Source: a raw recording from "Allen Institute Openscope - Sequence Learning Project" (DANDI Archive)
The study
Head-fixed mice on a running wheel passively watch three 2 s greyscale natural movie clips (A, B, C) while two-photon microscopy images four visual cortical areas at two depths each. It asks whether cortical neurons come to predict a learned sequence, and whether this is common to several areas.

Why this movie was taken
It is one of many recordings, not chosen for what it shows. Awake female mouse 703102 (136 days; Cux2-CreERT2;Camk2a-tTA;Ai93) is 43 min into a training session, repeats 432-442 of 500, with one earlier training session on record. GCaMP6f in upper-layer excitatory neurons brightens when a cell fires. Posteromedial visual cortex (PM), one plane 261 µm deep. Left: fluorescence. Right: dF/F against each pixel's median in this clip, black 0% to white +39%, extra smoothing. Four raw frames averaged per frame, about 0.42 s apart, 0-59.32 s; 1.21 µm pixels. Motion-corrected by the authors; flickering speckle is noise. Clips run back to back: A at -1.2 s, B 0.8, C 2.8, A 4.8, then A every 6 s. Mean running speed per 3 s: 18 40 36 34 32 24 5 32 34 32 29 14 13 31 16 20 31 35 31 30 cm/s. Cells active throughout may look dark on the right.

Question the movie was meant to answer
Which cells change brightness, when, and is there any relation to the clips, their order or running?

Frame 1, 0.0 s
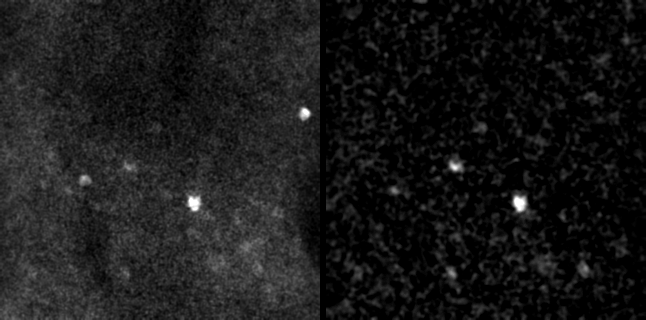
Excitatory neurons in the upper layers of PM, a higher visual area, receive input from primary visual cortex and other areas, and their firing also depends on locomotion and arousal. When one spikes, calcium enters through voltage-gated channels and binds GCaMP6f. Fluorescence rises within tens to hundreds of milliseconds and decays over several hundred more, so each 0.42 s frame reports recent spiking, not single spikes. The experiment asks whether repeated A-B-C clips make these cells respond by clip, or anticipate what comes next.

Now, about 1.2 s into clip A with the mouse running, activity is sparse. One soma below the centre of the field is far above its own median, so it has probably just fired a burst. A dimmer neighbour toward the left is also raised, and a few other cells are weakly so. The cell near the right edge is bright in raw fluorescence but shows no rise over its median, which fits sustained firing or simply high indicator level or resting calcium. Most of the field is diffuse, probably neuropil and quiet or out-of-focus cells, and the broad dark bands are probably shadows of overlying vessels. One frame cannot link any cell to A or to running; that needs recurrence across the 6 s cycle.

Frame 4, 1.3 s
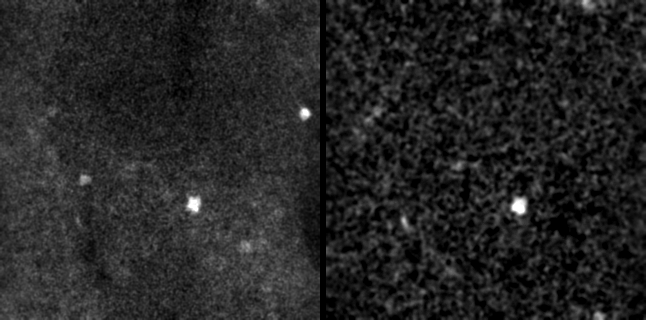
Different cells are firing in brief, separate bouts as clip A gives way to B at 0.8 s. The neighbour to the left of the central soma was still rising at 0.0 s. It peaked near 0.4 s, stayed raised at 0.8 s and is almost back to its median now, consistent with a short burst late in A followed by calcium clearance and indicator decay. A lower-right cell brightened more briefly, around 0.4 s. The central soma dimmed through 0.4-0.8 s and is bright again at 1.3 s, so it probably fired a second time, about half a second into B.

A thin process on the left, beside a vessel shadow, lit up at 0.8 s and is fading. It is probably a dendrite or axon whose soma lies outside this plane. The whole field is also raised now, but the vessel shadows gain about as much as the bright tissue. Neuropil fluorescence should rise least where vessels block it, so stray light from the screen explains this better than a neuropil response to B. One transition cannot establish clip tuning.

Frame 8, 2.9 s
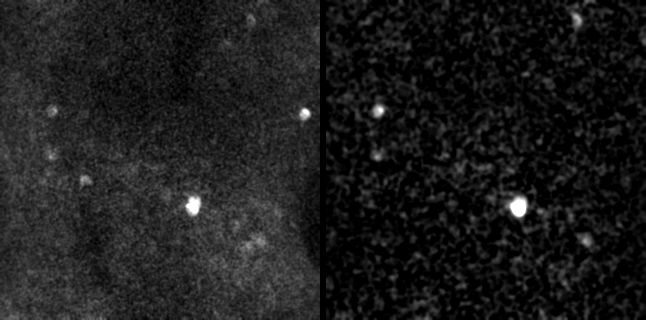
The active set is turning over while B runs, and it changes before C begins at 2.8 s. The central soma stays high throughout, dips slightly near 2.1 s, then climbs to its brightest yet. Calcium from the burst at 1.3 s should have decayed noticeably by now, so it has probably kept spiking across the B-C boundary. Its left neighbour brightened again briefly at 1.7 s, so it too fired a second short bout.

An upper-left cell, faint at 1.3 s, rises from about 2.1 s and is bright at 2.5 s, too early to be answering C. Late-B content, anticipation of C or unrelated firing could each explain it. A lower-right cell also begins rising before the switch. A weaker cell below the upper-left one and a cell at the upper right stand out only at 2.9 s, so late-B and very early C drive cannot be separated.

The thin process has returned to baseline, and two small patches on the left flashed only near 1.7-2.1 s. The diffuse rise collapsed by 2.5 s, with B still playing, and is returning as C starts. Screen brightness that changes within each clip would do this, so the diffuse level is a poor guide to firing here.

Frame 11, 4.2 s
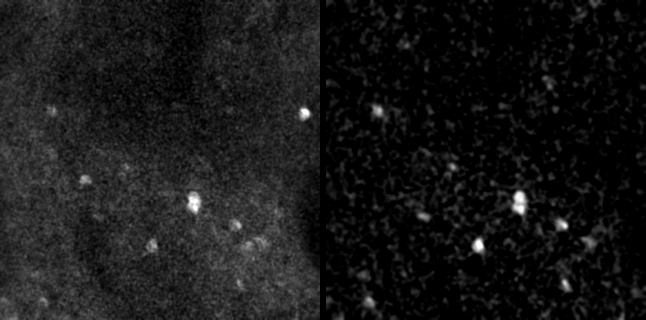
Firing passes from one small group of cells to another within clip C, so these neurons do not simply stay on for the whole clip. The upper-left cell, the cell below it and the upper-right cell all peak near 3.4 s, about 0.6 s into C. The lower of the left pair is nearly back to baseline by 3.8 s and the upper-right cell by 4.2 s, while the upper-left cell fades more slowly. A cell below and left of the central soma switches on by 3.8 s, along with one at the lower right. Another, right of the central soma, joins at 4.2 s.

The central signal now resolves into two adjacent bodies, the upper one emerging as the lower one dims. They are probably two neighbouring neurons, so the earlier single-soma account may have mixed their activity.

Changing scene content could drive this handover. Mean running speed also rises from 18 to 40 cm/s between the 3 s bins, but a uniform locomotor boost would not explain cells falling silent as others start.

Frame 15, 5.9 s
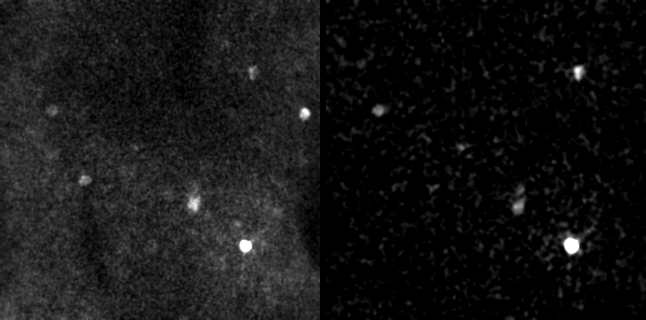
Clip A (from 4.8 s) brings in a new, smaller active set as the C-phase cells fall silent. The cells flanking the central pair had dimmed sharply by 4.6 s, before C ended, so loss of drive from C's late content fits better than the switch itself. One lower-right cell brightens briefly at 5.0 s. By 5.5 s its neighbour, only dim before, and an upper-right cell are both strongly raised; the neighbour stays saturated, probably from a sustained burst, while the upper-right cell is already fading.

These rises fit a response about 0.5 s into A. Yet 0.0 s was nearly the same phase of A, and then the central soma dominated, its left neighbour was raised and this burst was absent. Responses are therefore variable, or these bouts are unrelated to A. Mean running speed is 40 cm/s for this whole bin, too coarse to explain the timing.

A body just above the central pair flashes at 5.5 s, probably a third neuron.

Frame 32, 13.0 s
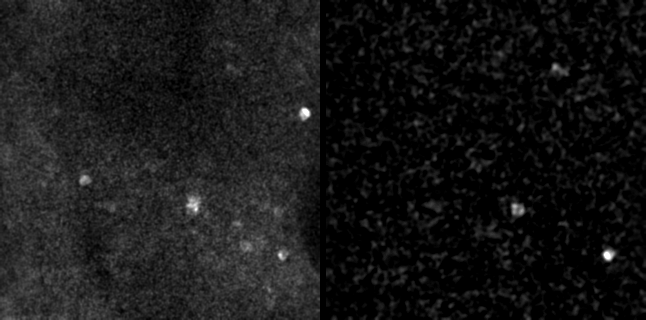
A pair of adjacent lower-right neurons fires in long bouts that cross clip boundaries. The lower cell stays saturated from A through late B (8.4 s), weakens by 9.3 s early in C, rebounds at 9.7-10.1 s and is near its median by 10.9 s. The rebound means a fresh burst rather than a smooth taper, and the whole bout far outlasts GCaMP6f decay. It does not burst again at 11.8 s, in the next A, which weakens the idea that A drives it. Its upper-left neighbour is raised from 6.3 s, dims near 7.2 s, peaks at 8.4 s late in B and is raised again at 9.7 s, so the two are partly active together. A right-edge cell fires strongly at 8.8 s and fades by 9.7 s.

Two cells hint at recurrence. The lower of the left pair is raised at 9.3 s, about 0.5 s into C, as it was at 3.4 s. The central pair brightens at 11.8 s, about 1 s into A, and stays strong to 12.6 s, resembling 0.0 s, but it was only modest at 5.9 s.

The diffuse signal peaks early in B (7.6 s) and early in C (9.3 s), and flashes at the A onset at 10.9 s before vanishing within one frame. That drop is too complete for widespread GCaMP6f decay and supports screen light. Running holds at 32-36 cm/s, so mean speed does not explain the turnover. A far lower-right cell, just detectable at 12.6 s in late A, is bright at 13.0 s, just into B.

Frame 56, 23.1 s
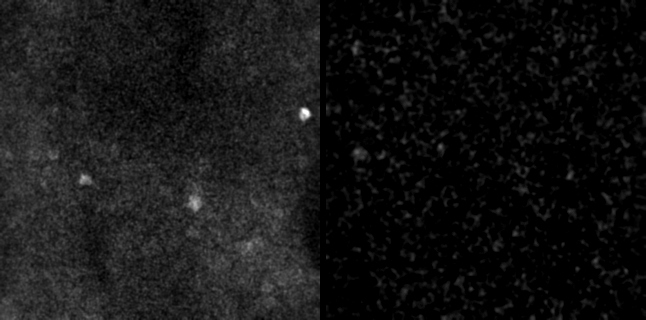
PM moves from a few clip-timed bouts into a sparse period, though some cells keep firing at phases they used before. The far lower-right cell stays bright until 13.5 s and fades through B. At 15.6 s, 0.8 s into C, an upper-right cell and the lower of the left pair fire together, as both did at 3.4 s. A lower-right cell then flashes at the A onset at 16.8 s. Another is raised at 17.2 s, its rim brighter than its centre, as expected when GCaMP6f is largely excluded from the nucleus. Few cells stand out by 18.5 s.

The lower-left cell of the pair is nonetheless strong again at 21.5 s, 0.7 s into C, together with the upper-left cell. Its rises at 3.4, 9.3, 15.6 and 21.5 s mark four successive C clips, the first convincing clip-locked response, most simply driven by early-C content. The far lower-right cell is only weakly raised at 18.9 s, just into B. The central pair stays near its median at 17.2 and 18.1 s, which weakens its suggested recurrence in A.

Mean running falls to 5 cm/s from 18 to 21 s, but firing remains sparse when the next mean is 32 cm/s, so slowing alone does not explain the quiet. In other mice, PM activity on average falls, not rises, with speed during visual stimulation [PMC8967903].

The diffuse signal has separate peaks in B (19.4-20.2 s) and early C (21.0 s), with a late-B dip, as in earlier cycles. Its pattern is kept while the mouse slows, again as screen light would behave.

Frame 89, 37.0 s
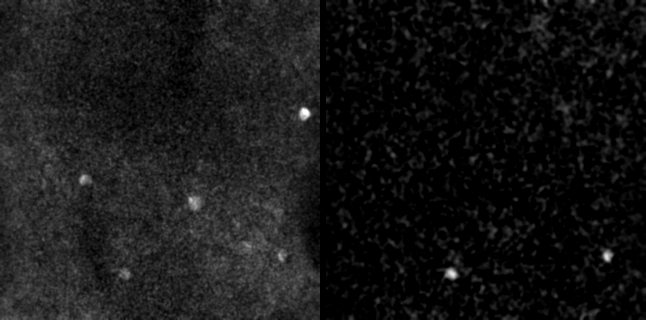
PM keeps firing in brief bouts, and one neuron is now active at every A-B switch. The far lower-right neuron is raised at 24.8 s, at 30.7-31.1 s and again now, as it was at 13.0 s and weakly at 18.9 s. That makes five successive switches, though it missed those at 0.8 and 6.8 s. It is already faintly raised at 30.7 and 36.6 s, before or at the very end of A, so its drive probably begins in late A rather than with the picture of B.

Other cells fire without such regularity. A left-side cell is active repeatedly from 24.0 to 26.9 s. A right-edge cell saturates at 29.4-29.9 s in A, and the central pair is modestly raised from 29.9 to about 31.5 s, about 1 s into A at its start. A right-side neuron saturates from 34.1 to 34.9 s, spanning C to A, and is back to its median by 36.2 s. The bottom-left neuron fires at 33.2 s, 35.3 s and most strongly at 36.6 s, in early C, early A and late A, so its bouts do not follow clip onsets. The left cell that marked four successive C clips is barely raised at 27.3 s and absent around 33.4 s, so its response is not obligatory.

Mean running halves to 14 cm/s from 33 s, yet cells keep firing, which weakens slow running as a sufficient cause of the earlier quiet. The diffuse signal again has two peaks, early in B (31.6 s) and early in C (33.2 s), with a dip between, so it still follows the clips.

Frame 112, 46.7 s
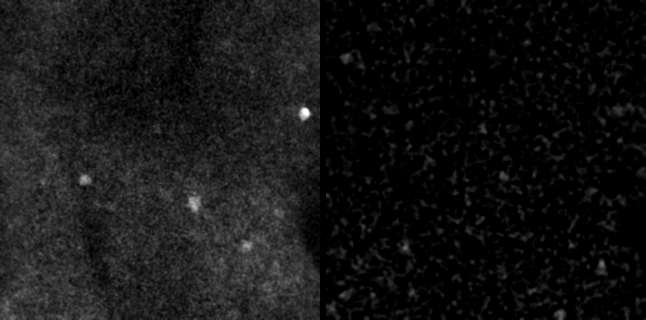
The far lower-right neuron again marks the change from A to B. The cell is absent at 42.1 s, bright at 42.9 s (about 0.1 s into B), peaks at 43.3-43.8 s and is nearly gone by 44.6 s. It has now fired at six successive A-B switches, weakly at one of them, from 13.0 s on. Mean running near these switches ranged from 5 to 34 cm/s, so speed is an unlikely cause. A rise that early leaves little time for a visual response to B, so drive from late A or anticipation of B is possible. The 0.42 s frames and fixed order cannot separate these.

A second clip-locked cell returns too. The lower of the left pair fires at 39.5 s and 45.4 s, both 0.6-0.7 s into C, the phase it used in the first four C clips. The upper-right cell that joined it at 3.4 and 15.6 s fires strongly from 39.1 s and outlasts C, fading by about 41 s.

A cell just below and left of the A-B neuron fires from 41.7 to 43.3 s, bridging A and B. The cell just above the central pair follows at 44.6 s, and a bottom cell fires at 45.9 s in C. By 46.7 s PM is quiet.

The bottom-left neuron is silent at 42.9 and 45.4 s, so its earlier bouts look unrelated to clip onsets. The diffuse signal peaks at 43.3 s in B and again at 45.0-45.4 s in C, with a late-B dip between, repeating its timing in every earlier cycle.

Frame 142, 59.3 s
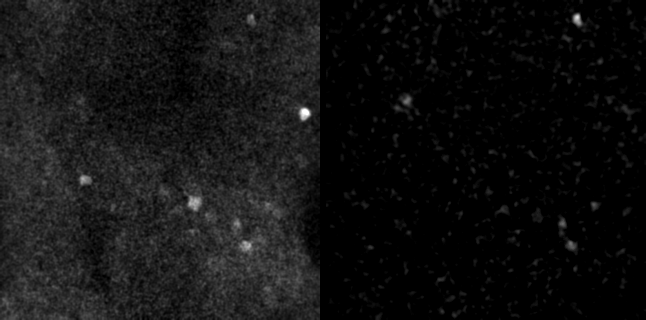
A strong burst in one lower-right neuron dominates the last cycle, lasting seconds and later joined by a close neighbour. The neuron begins to rise by 55.1 s and is saturated by 55.5 s, about 0.7 s into B, when thin processes radiating from it also light up. These are probably proximal dendrites, where back-propagating spikes open calcium channels. It stays high to 58.5 s, too long for a single burst's decay. Its upper-left neighbour, faint at 56.4 s, is saturated by 58.1 s in C. Both have nearly emptied by 59.3 s, 0.5 s into A. This resembles the sustained bout around 5.5-10 s, in the same pair. That one was already strong in A, so clip locking looks weak. Steady running at about 30 cm/s does not explain either onset.

Cells locked to particular moments keep their timing around it. The far lower-right A-B neuron is bright at 48.8 s, right at the switch, and at 54.7-55.1 s, so it has fired at all eight switches since 13.0 s. An upper-right cell saturates at 47.5 and 53.4 s, each 0.6-0.7 s into A, as it did at 5.5 s and more weakly at 41.7 s, which suggests an intermittent response to early A. The left cell that favours C is weak at 51.3 s and 57.6 s.

Other cells fire briefly: one up and left of the central pair at 48.0 s, a right-edge cell at 53.9-54.3 s, and different upper cells now. The diffuse signal again peaks in B and early C with a late-B dip. This fixed, field-wide pattern follows the sequence, most likely as screen light.

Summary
Upper-layer excitatory neurons in PM combine visual input with locomotion and arousal. Spiking opens calcium channels, and GCaMP6f reports the calcium. Over ten A-B-C cycles the population stayed sparse: a few cells fired at once, and the active set turned over within a second or so.

The central pair dominated from 0 to about 5 s, fired again near 11.8-13.5 s and weakly near 30-31.5 s. A lower-right neuron fired from 5.5 to about 10 s, with a rebound at 9.7 s, and again at 55.1-58.5 s. Both bouts were shared in part by its neighbour, and the second lit nearby processes, probably dendrites. Single-cell firing was sparse between about 18 and 24 s, partly while the mouse slowed.

Against this irregular firing, three neurons recurred at fixed moments: one at the A-B switch, one about 0.6 s into C and one about 0.7 s into A. The diffuse signal repeated nearly the same time course every cycle, and vessel shadows rose almost as much as bright tissue. It is most likely screen light rather than neuropil.

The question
Many cells changed brightness, and most bouts did not recur reliably, but a few cells were clearly related to the clips. The far lower-right cell fired at all eight A-B switches from 12.8 s on, weakly at 18.8 s, after missing the first two. The lower of the left pair fired clearly in seven of ten C clips and weakly in two more. An upper-right cell fired in four of nine A clips. These phases are far more consistent than shuffled timing would give. A second upper-right cell fired at 3.4, 15.6 and 39.1 s in C but also at 59.3 s in A, so its tuning is uncertain.

Order alone cannot separate content from prediction here. However, in a later random-order recording of this field, the cell at the A-B neuron's position responded at the end of all seven A clips, whether B, C, A or grey followed, and at none of the 23 other switches. Drive from the end of A therefore explains it better than prediction of B.

Running explains little. Activity did not correlate with mean speed, cells turned over at steady speed and fired at 13-16 cm/s, and firing stayed sparse after speed recovered at 21-24 s.

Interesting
1. The A-B neuron seems to signal that A is ending. It did so two days earlier too, and five days later with the mouse still and the order random. Content of A's last frames is the simplest cause; a learned expectation that something will change is not excluded. That it fired at all seven A endings is fairly sure; that it is the same cell rests on position. Truncate A early, or hold its last frame, and see whether the response moves with the content or with the expected time.

2. Adjacent cells shared bouts lasting seconds, at the centre and lower right, far beyond GCaMP6f decay. Shared input or recurrent excitation could sustain them. The long duration is fairly sure; true co-firing is less so, since neighbours can contaminate each other's signal. Demix the signals, then measure correlation against distance and test connections with single-cell photostimulation.

3. The right-side cell and a left-side cell stay bright in raw fluorescence throughout, with little change over their medians, and both are present in recordings two days earlier and five days later. That survival argues against rapid death from calcium overload. They could fire steadily or simply express more indicator. Cause unknown. Check for a filled nucleus at high zoom and record their spiking directly.

